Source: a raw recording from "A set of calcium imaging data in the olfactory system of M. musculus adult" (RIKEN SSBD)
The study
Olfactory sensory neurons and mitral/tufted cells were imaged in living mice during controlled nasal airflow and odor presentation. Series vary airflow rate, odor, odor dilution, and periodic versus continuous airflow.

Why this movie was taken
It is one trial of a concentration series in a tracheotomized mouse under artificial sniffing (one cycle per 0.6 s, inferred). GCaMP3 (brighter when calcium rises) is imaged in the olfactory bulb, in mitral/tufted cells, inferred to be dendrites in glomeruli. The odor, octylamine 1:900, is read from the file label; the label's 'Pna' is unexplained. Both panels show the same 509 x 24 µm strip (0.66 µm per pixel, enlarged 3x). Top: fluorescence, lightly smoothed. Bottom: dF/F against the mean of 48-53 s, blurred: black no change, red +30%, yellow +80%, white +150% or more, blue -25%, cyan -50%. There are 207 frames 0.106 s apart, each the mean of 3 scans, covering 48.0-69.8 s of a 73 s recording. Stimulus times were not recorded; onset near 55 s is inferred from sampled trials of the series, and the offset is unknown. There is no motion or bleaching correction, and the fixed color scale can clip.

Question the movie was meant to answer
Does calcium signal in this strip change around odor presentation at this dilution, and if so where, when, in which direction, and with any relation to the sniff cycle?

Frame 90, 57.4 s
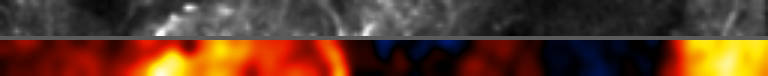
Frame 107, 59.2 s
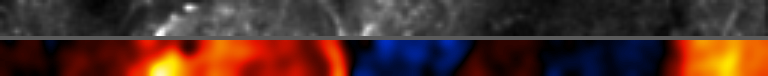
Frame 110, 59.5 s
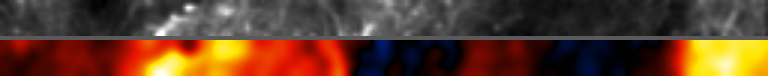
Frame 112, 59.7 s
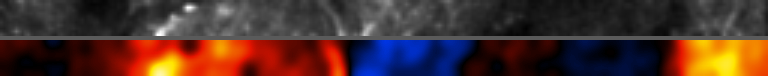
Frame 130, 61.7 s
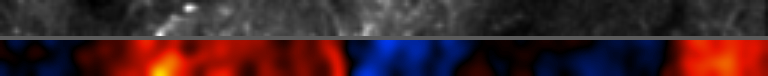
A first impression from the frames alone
The sniff pulse comes earlier in the cycle during odor in weakly responding tissue, then returns. Seen and measured in the notes: during odor the patch peaks about 0.07 s earlier and the opposite end about 0.1 s earlier, with an unchanged 0.6 s period, and the timing drifts back after the response. A declining baseline can make peaks look earlier, but a rough estimate from the notes' values gives only a few milliseconds in the patch. At the opposite end it could explain a few tens of milliseconds early on, so the patch is the cleaner evidence. Inference: weak odor input may reach its axons earlier in the sniff than airflow-driven input, or inhibition may cut the pulse short. Phase advance of mitral cells during odor is known from other work; here it appears in a weak responder and reverses.

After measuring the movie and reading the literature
Odor makes the sniff-locked pulse come earlier
In one recording, a weakly responding area of the mouse olfactory bulb peaked about 65-90 ms earlier in all 9 artificial sniffs counted during the odor response and then drifted back over about 4 seconds, which resembles the already known odor-driven timing shift of the bulb's output neurons.

Before odor, the brightest patch of the strip brightens once per artificial sniff. During the odor response the pulse arrives earlier: 9 of 9 peaks and 8 of 8 troughs precede the earliest of 11 pre-odor ones. The advance is 71 ms with the pre-odor period and 65-98 ms across plausible periods. The left end also moves, by 85-118 ms; there all 9 peaks but only 4-7 of 8 troughs fall outside the pre-odor range. The first reader saw the shift correctly. This is one trial in one mouse with no second movie.

The decisive tests are unavailable: no airflow trace, raw scans, blank trial or sensory-axon movie. What can be checked holds. A synthetic rhythm on the real slow trend shows no shift; regressing out motion leaves -75 ms and the separately scaled dF/F panel gives -72 ms; simulated three-scan averaging returns known shifts correctly.

A pump-timing change is the rival to take most seriously, since 7 of 7 regions move earlier. It cannot be the whole story: the dim area's lag behind the patch goes 94, 147, 90 ms. But some shared part is possible, and the dim edge beside the patch shifts nearly as much as the patch. Full return is also period-dependent: 0 of 6 late peaks lie outside the pre-odor range with the pre-odor period, 5 of 6 with a period 1 ms longer. The gradual recovery from 61 to 65 s does not depend on this.

The mechanism is inference. Spill from strong responders needs impossible weights. The change in the patch resembles a subtraction peaking about 90-110 ms after those responders, with reduced amplitude, as delayed inhibition would give. Yet inhibition that only shortens the pulse would leave the rise in place, and the rise advances too. The shift also does not follow the mean: it is -70 ms with the mean at +16%, and recovers from -50 to -31 ms while the mean stays at -9%. A mixture of odor excitation and inhibition on an airflow-driven rhythm fits best; earlier input to the axons is untested.

The result is ordinary. The nearest paper I opened, PMC7378796, reports putative mitral cells peaking about 62 ms earlier during excitatory odors. It cites Iwata, Kiyonari and Imai 2017, 'Mechanosensory-based phase coding of odor identity in the olfactory bulb', probably this dataset's paper, which I could not open. What is left is a small detail, the loose link between timing and net response in a weak responder.

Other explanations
1. Pump or airflow timing change. For: 7 of 7 regions move earlier. Against: relative phase changes by about 53-62 ms between dim area and patch and returns, and recovery is gradual. As sole cause under 3%; a shared part of the shift remains possible (about 10-15% that it is large).
2. Declining baseline: null shift near zero in patch and left end. Under 1%.
3. Spill of light from strong responders. Against: explaining the patch as scaled pre-odor rhythm plus scaled responder signal needs impossible weights (-7.5 and 11.2, or 5.3 and -5.9); shift is even across x 345-480. About 2% for the patch; not tested for the left end, whose mean rises up to 61%.
4. Motion or focus: cycle displacement about 0.1 enlarged pixel during odor (up to 0.2 late); motion-regressed gain keeps the shift. Focus not tested. About 2%.
5. GCaMP3 nonlinearity: at equal mean (71.0 and 71.3) phase still differs by 83 ms. About 3%; not modeled.
6. Projection, averaging or excerpting: three-scan averaging recovers known shifts correctly; smoothing is spatial; gamma was undone and few pixels clip (0.04%). Unlikely.

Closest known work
Nearest opened: PMC7378796. Whole-cell recordings in anesthetized mice: putative mitral cells peak at 207 versus 269 ms after inhalation during excitatory odors (about 62 ms earlier, 21 cell-odor pairs), graded with firing rate; putative tufted cells do not shift. It credits Fukunaga 2012 and Igarashi 2012. Same: direction and size. Differs: single-cell spikes and excitatory responses, against bulk calcium in a patch with brief excitation then mild suppression. Left as new: only the loose relation of shift to mean level, and the slow recovery, in one trial.
Iwata et al. 2017 (not found in PMC, not opened): by title the same phenomenon.
PMC12236928 (opened): cites earlier work on sister cells differing in phase; early inhibition in cells of late glomeruli; no airflow-only rhythm in passages read.
PMC6597857 (opened): inhalation-linked suppression under artificial inhalation; passages read do not cover phase shift.
PMC8578712, PMC3610170, PMC10957668, PMC13684750 (opened by word search): nothing nearer in the passages returned.
PMC3027679 (not opened): nasal flow shapes bulbar odor response in rats.

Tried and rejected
Rejected: detrending artefact, pump slip as sole cause, spill into the patch, motion, display scaling, three-scan averaging.
Corrected from my first draft: the shift is not 'mostly recovered' when suppression is deepest; it is then still -50 to -31 ms. The trough count at the left end is only 4-7 of 8.
Failed or unusable: first registration attempt; spot centroid, contaminated by a neighboring axon; three searches refused at the limit.

